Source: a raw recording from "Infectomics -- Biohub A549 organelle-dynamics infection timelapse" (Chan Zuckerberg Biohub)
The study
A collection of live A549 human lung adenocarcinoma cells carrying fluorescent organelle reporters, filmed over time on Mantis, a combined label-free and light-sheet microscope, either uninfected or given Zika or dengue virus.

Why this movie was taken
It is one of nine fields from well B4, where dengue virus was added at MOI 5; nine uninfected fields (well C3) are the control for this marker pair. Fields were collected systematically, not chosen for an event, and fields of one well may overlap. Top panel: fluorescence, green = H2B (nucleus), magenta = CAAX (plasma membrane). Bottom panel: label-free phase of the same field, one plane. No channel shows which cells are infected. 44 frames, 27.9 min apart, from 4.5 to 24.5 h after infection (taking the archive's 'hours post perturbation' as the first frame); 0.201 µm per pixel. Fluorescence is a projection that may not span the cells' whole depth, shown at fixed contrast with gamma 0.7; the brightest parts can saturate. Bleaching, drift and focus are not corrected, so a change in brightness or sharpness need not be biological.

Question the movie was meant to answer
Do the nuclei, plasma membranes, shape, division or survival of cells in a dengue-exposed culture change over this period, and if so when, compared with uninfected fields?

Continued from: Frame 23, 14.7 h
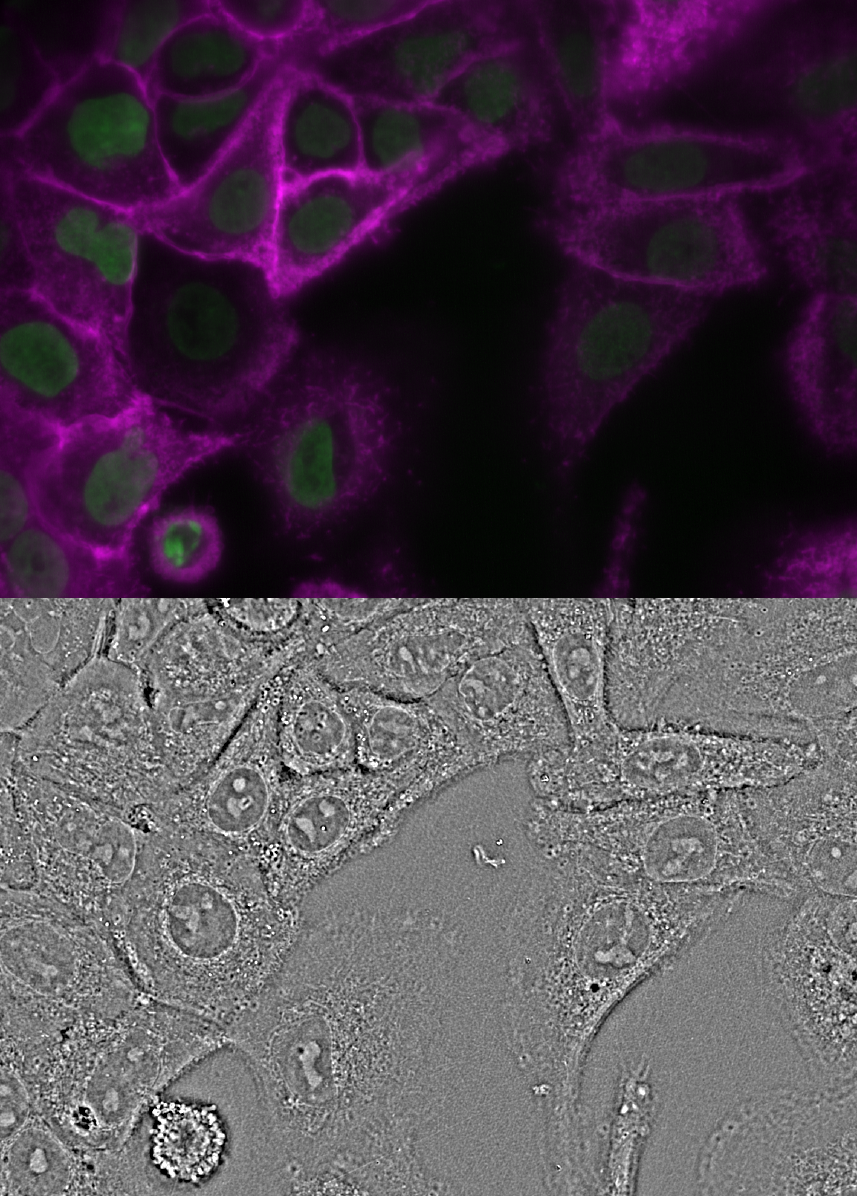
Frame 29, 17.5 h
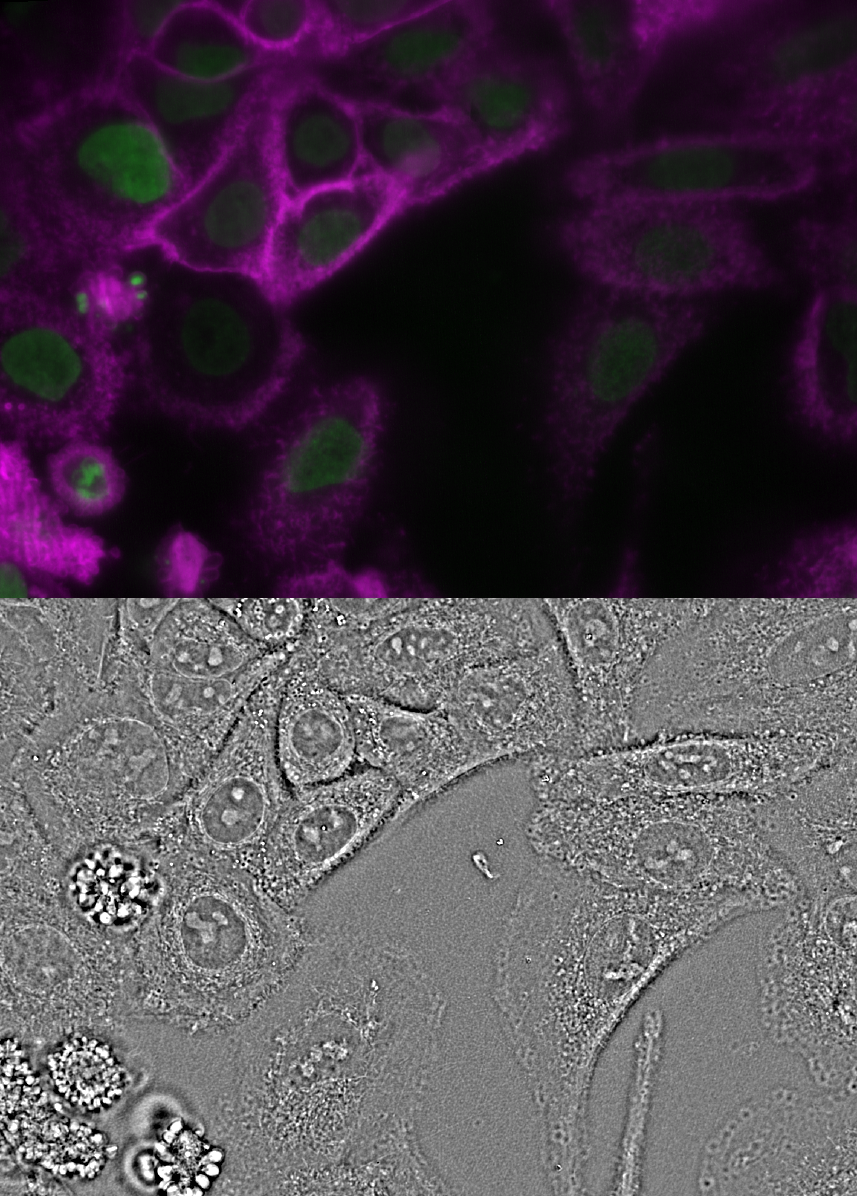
Death now spreads through the lower-left sheet, so the single-cell event at 14.7 h has become a local cluster. The budded-nucleus partner and a separate cell with a bilobed nucleus both look flat at 15.7 h, yet by 16.1 h both have contracted into blebbing bodies. A cell at the corner has also rounded up and blebbed by 16.6 h, and another blebbing mass joins it by 17.5 h. The partner's H2B condenses into clumps. The bilobed cell's H2B nearly disappears on rounding, then returns at 17.5 h as separate fragments around a CAAX-rich core. Such nuclear breakup strongly favours apoptosis over mitosis, probably through caspase-driven contraction and DNA cleavage.

The first dying cell pushes its chromatin out to one side in a hollow H2B sphere, probably an apoptotic body or bleb with chromatin marginated at its edge, which is out of focus at 17.5 h.

The central sheet and far-side cells stay intact. Clustering could reflect shared infection timing, neighbour signalling or local stress. Three uninfected fields show no such blebbing cluster by this time, which makes dengue a more likely contributor, although one well of each kind cannot prove it. The brightening upper-left nucleus reaches nearly three times its neighbours' H2B without dividing.

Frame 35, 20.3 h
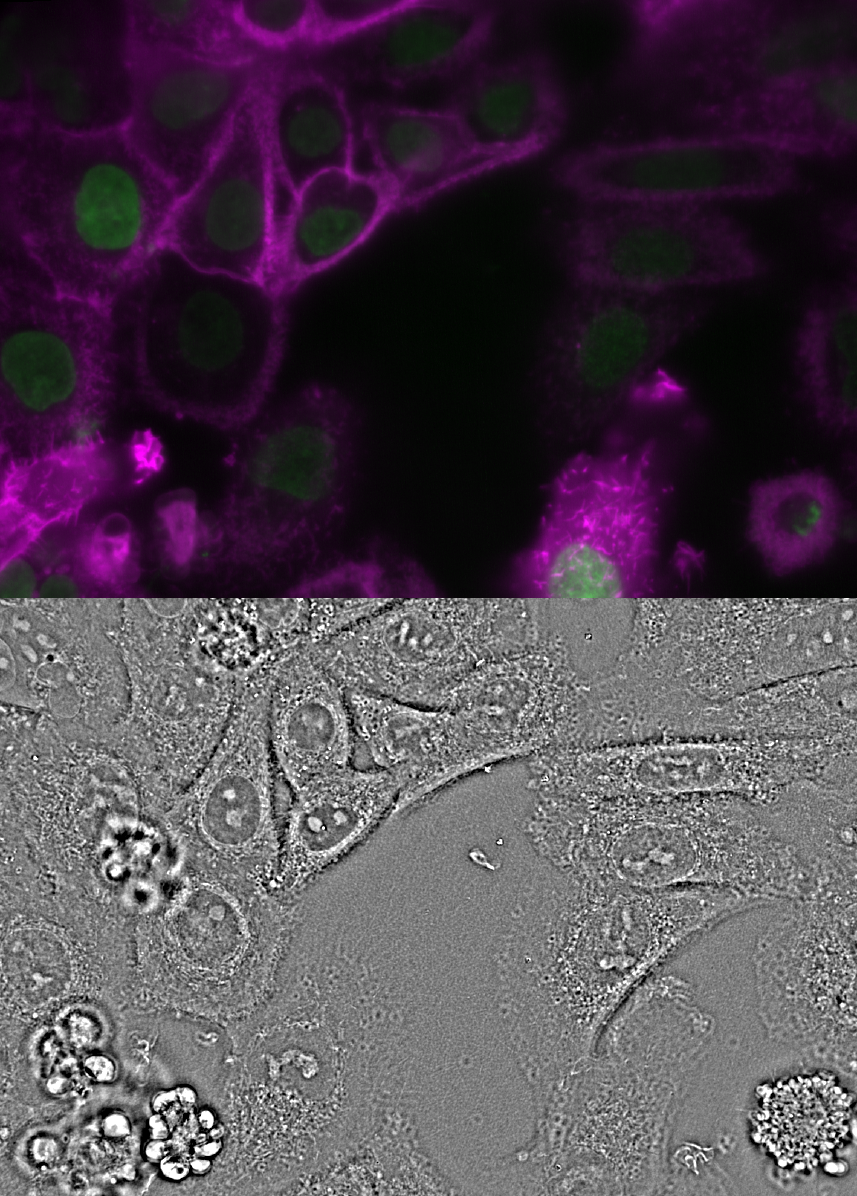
Death is no longer confined to the lower-left cluster. A flat cell across the gap contracts on retraction fibres at 18.5 h and blebs by 18.9 h. Its H2B shrinks to a clumped crescent inside a CAAX ring, which favours apoptosis with chromatin marginated at the nuclear edge over mitosis. In the upper-left sheet, the upper daughter of the fourth division also dies: its nucleus is intact at 18.0 h, and at 18.5 h a refractile blebbing body and small H2B remnants stand in its place, while its sister's nucleus persists. It died about 9.5 h after that division, so completing mitosis did not protect it. Scattered deaths weaken a purely neighbour-driven cause, but do not establish dengue as the cause.

The older corpses swell into larger, smoother blebs, and their H2B appears as hollow spheres before fading from view, through breakdown or leaving focus.

Motility persists alongside death. A strongly expressing cell crawls in from below: its CAAX-rich tip, probably an actin-driven ruffle, advances from 18.5 h, and the nucleus follows by 19.8 h. The small daughter wedged between the two sheets has moved out of view by 19.4 h, and cell-free space opens where it had been. The central sheet stays intact and I see no division.

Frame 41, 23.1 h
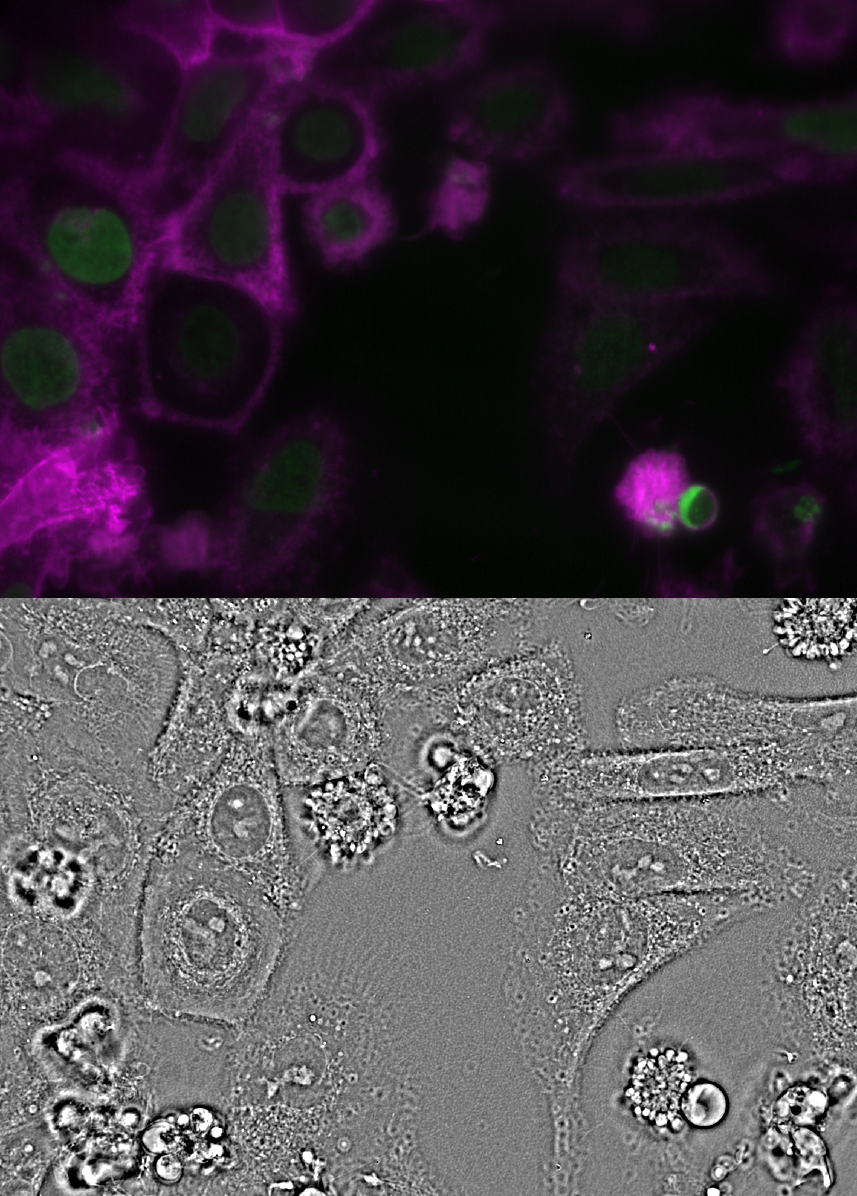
Death now reaches the central sheet and the migrating cell, so the sheet I called intact at 20.3 h is coming apart. A flat cell at the gap's upper edge contracts into a blebbing body by 20.8 h. Its H2B is in fragments by 22.2 h as the blebs enlarge, which favours apoptosis. Its neighbour keeps a smooth nucleus until 22.6 h, then rounds and blebs by 23.1 h around a small H2B mass. With their junctions lost, the opening at the gap's upper end widens.

At the upper right, another far-side cell retracts and becomes a blebbing body by 21.7 h. It is still blebbing at 23.1 h with no chromosome plate or daughters, so it is more likely dying than dividing.

The strongly expressing cell crawls on until 22.2 h, then collapses onto retraction fibres with dense H2B clumps by 22.6 h. Mitosis was possible then, but by 23.1 h it carries a hollow H2B-rimmed sphere at its side like the first dying cell's, probably marginated chromatin in a large bleb. Active motility thus did not predict survival.

Several neighbours keep intact nuclei, and a far-side cell still extends a lamella. I see no division. Uninfected fields remain free of blebbing and still divide in this interval, so dengue is the more likely driver, though no marker shows that these cells were infected.

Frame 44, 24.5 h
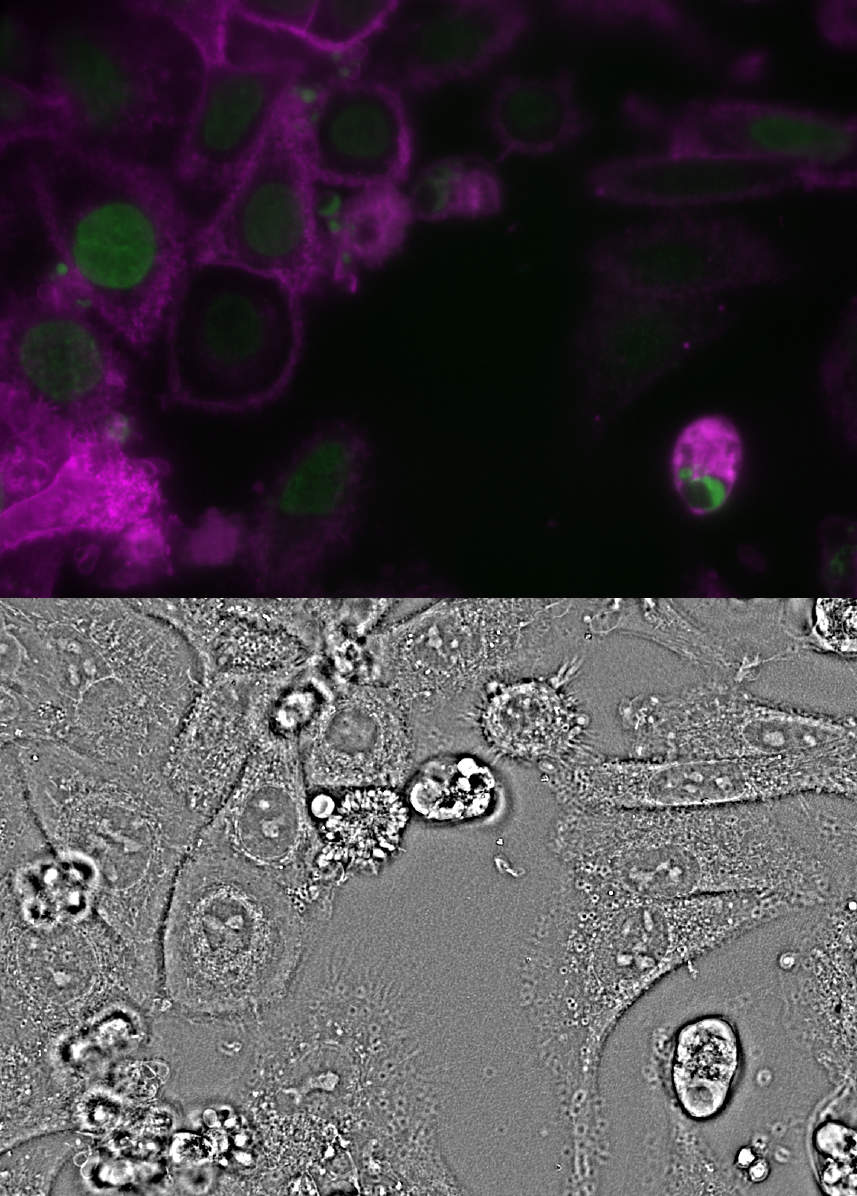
Dying cells move from blebbing to swelling. The former migrating cell still blebs at 23.6 h, but by 24.0 h it is a smooth oval, with one CAAX-lined envelope around both its body and an H2B crescent. Its blebs, including the one holding marginated chromatin, have probably merged as cortical contraction failed and water entered, as in secondary necrosis, though no marker tests membrane integrity. The first upper-edge corpse also becomes smoother and swollen.

Its neighbour's small nucleus breaks up by 23.6 h, and by 24.5 h H2B pieces sit in blebs beside the body, supporting an apoptosis-like death. Next to them, a cell flat at 24.0 h contracts onto retraction fibres by 24.5 h. It is one daughter of the division completed at 8.2 h, now 16 h on. Its nucleus has shrunk but its H2B is still smooth and round, favouring early death over mitosis, but the movie ends unresolved.

Left-sheet and far-side cells keep intact nuclei. Overall, clear divisions came before about 9 h and deaths from 13.8 h. Three uninfected fields show no comparable death and still divide at 24.5 h, so this shift fits a delayed effect of dengue exposure rather than imaging stress alone.

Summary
A549 cells hold a loose sheet through membrane contacts, crawl into open space, and must release adhesion and round up to divide. At 4.5 h one cell was in metaphase. By 5.0 h it had split, and by 5.4 h its daughters had decondensed their chromatin and were respreading. Further cells entered mitosis at about 6, 7.3 and 8.2 h, and the last clear division finished by about 10 h; the 6 h division left two unequal nuclei that came to share one membrane outline, probably a failed cytokinesis. Spreading and rearrangement then dominated, with intact nuclei at 11.9 h. From 13.8 h, flat cells contracted abruptly, blebbed and condensed or fragmented their H2B, an apoptosis-like sequence probably driven by caspases and actomyosin. Deaths clustered at the lower left by 17.5 h, appeared across the gap and in the upper-left sheet at 18.5 h, and reached the central sheet from 20.8 h and the upper right at 21.7 h, widening space that cells had helped close. Older corpses swelled, consistent with secondary necrosis. At 24.5 h, several neighbours still had intact nuclei and spread bodies.

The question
Yes for survival and shape; only partly for division. Death starts at 13.8 h here, and at about 13.8 and 17.5 h in two other fields of the dengue well. Three uninfected fields show no blebbing cluster to 24.5 h: high-contrast, bleb-like phase texture then covers 9–20% of the three dengue fields but 3–5% of the uninfected ones. Uninfected cells keep dividing to 24.5 h. This field shows no clear division after about 10 h, but the other two dengue fields each complete one (about 16 and 21.7 h, the later after at least 1.4 h with condensed, unseparated chromosomes), so division becomes sparse rather than blocked. H2B dims mainly in the first 6 h and equally in uninfected fields, so it is bleaching. CAAX dims alike until about 12 h, then falls further in dengue fields, probably as spread membrane area is lost. Because uninfected fields were imaged alike, light alone is an unlikely cause. Dengue is the most likely driver, but there is one well of each kind, fields may overlap, and no marker identifies infected cells. In another A549 study virus output peaked by 24 h and death became prominent at 48 h [PMC3817122], so death here is early.

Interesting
1. The adjoining paired-nuclei cells died about 2.3 h apart (13.8 and 16.1 h), and the first to die had apparently taken up H2B-bearing debris at about 7 h. They may share infection or death-protein levels, or one may have affected the other. The timing is fairly sure; kinship, engulfment and any link to death are guesses. Lineage tracking with a viral reporter and a caspase sensor could separate these.

2. Daughters of early divisions met different fates: one from the fourth division died at 18.5 h while its sister's nucleus persisted, one from the third contracted at 24.5 h, and both from the first migrated out of view alive. Identity is fairly secure from continuous tracking; the reason is unknown. A viral reporter in tracked sisters would test whether infection load decides. A large upper-left nucleus that brightened gradually to three times its neighbours from 12 to 18 h, without dividing, may have accumulated H2B or shifted in focus.

3. Dying cells formed hollow, H2B-rimmed spheres; one stayed within a swelling CAAX envelope at 24.5 h. This suggests marginated chromatin followed by secondary necrosis. The shape is clear, the mechanism only probable. Confocal stacks with a lamin marker, annexin V, propidium iodide and caspase inhibition would test it.

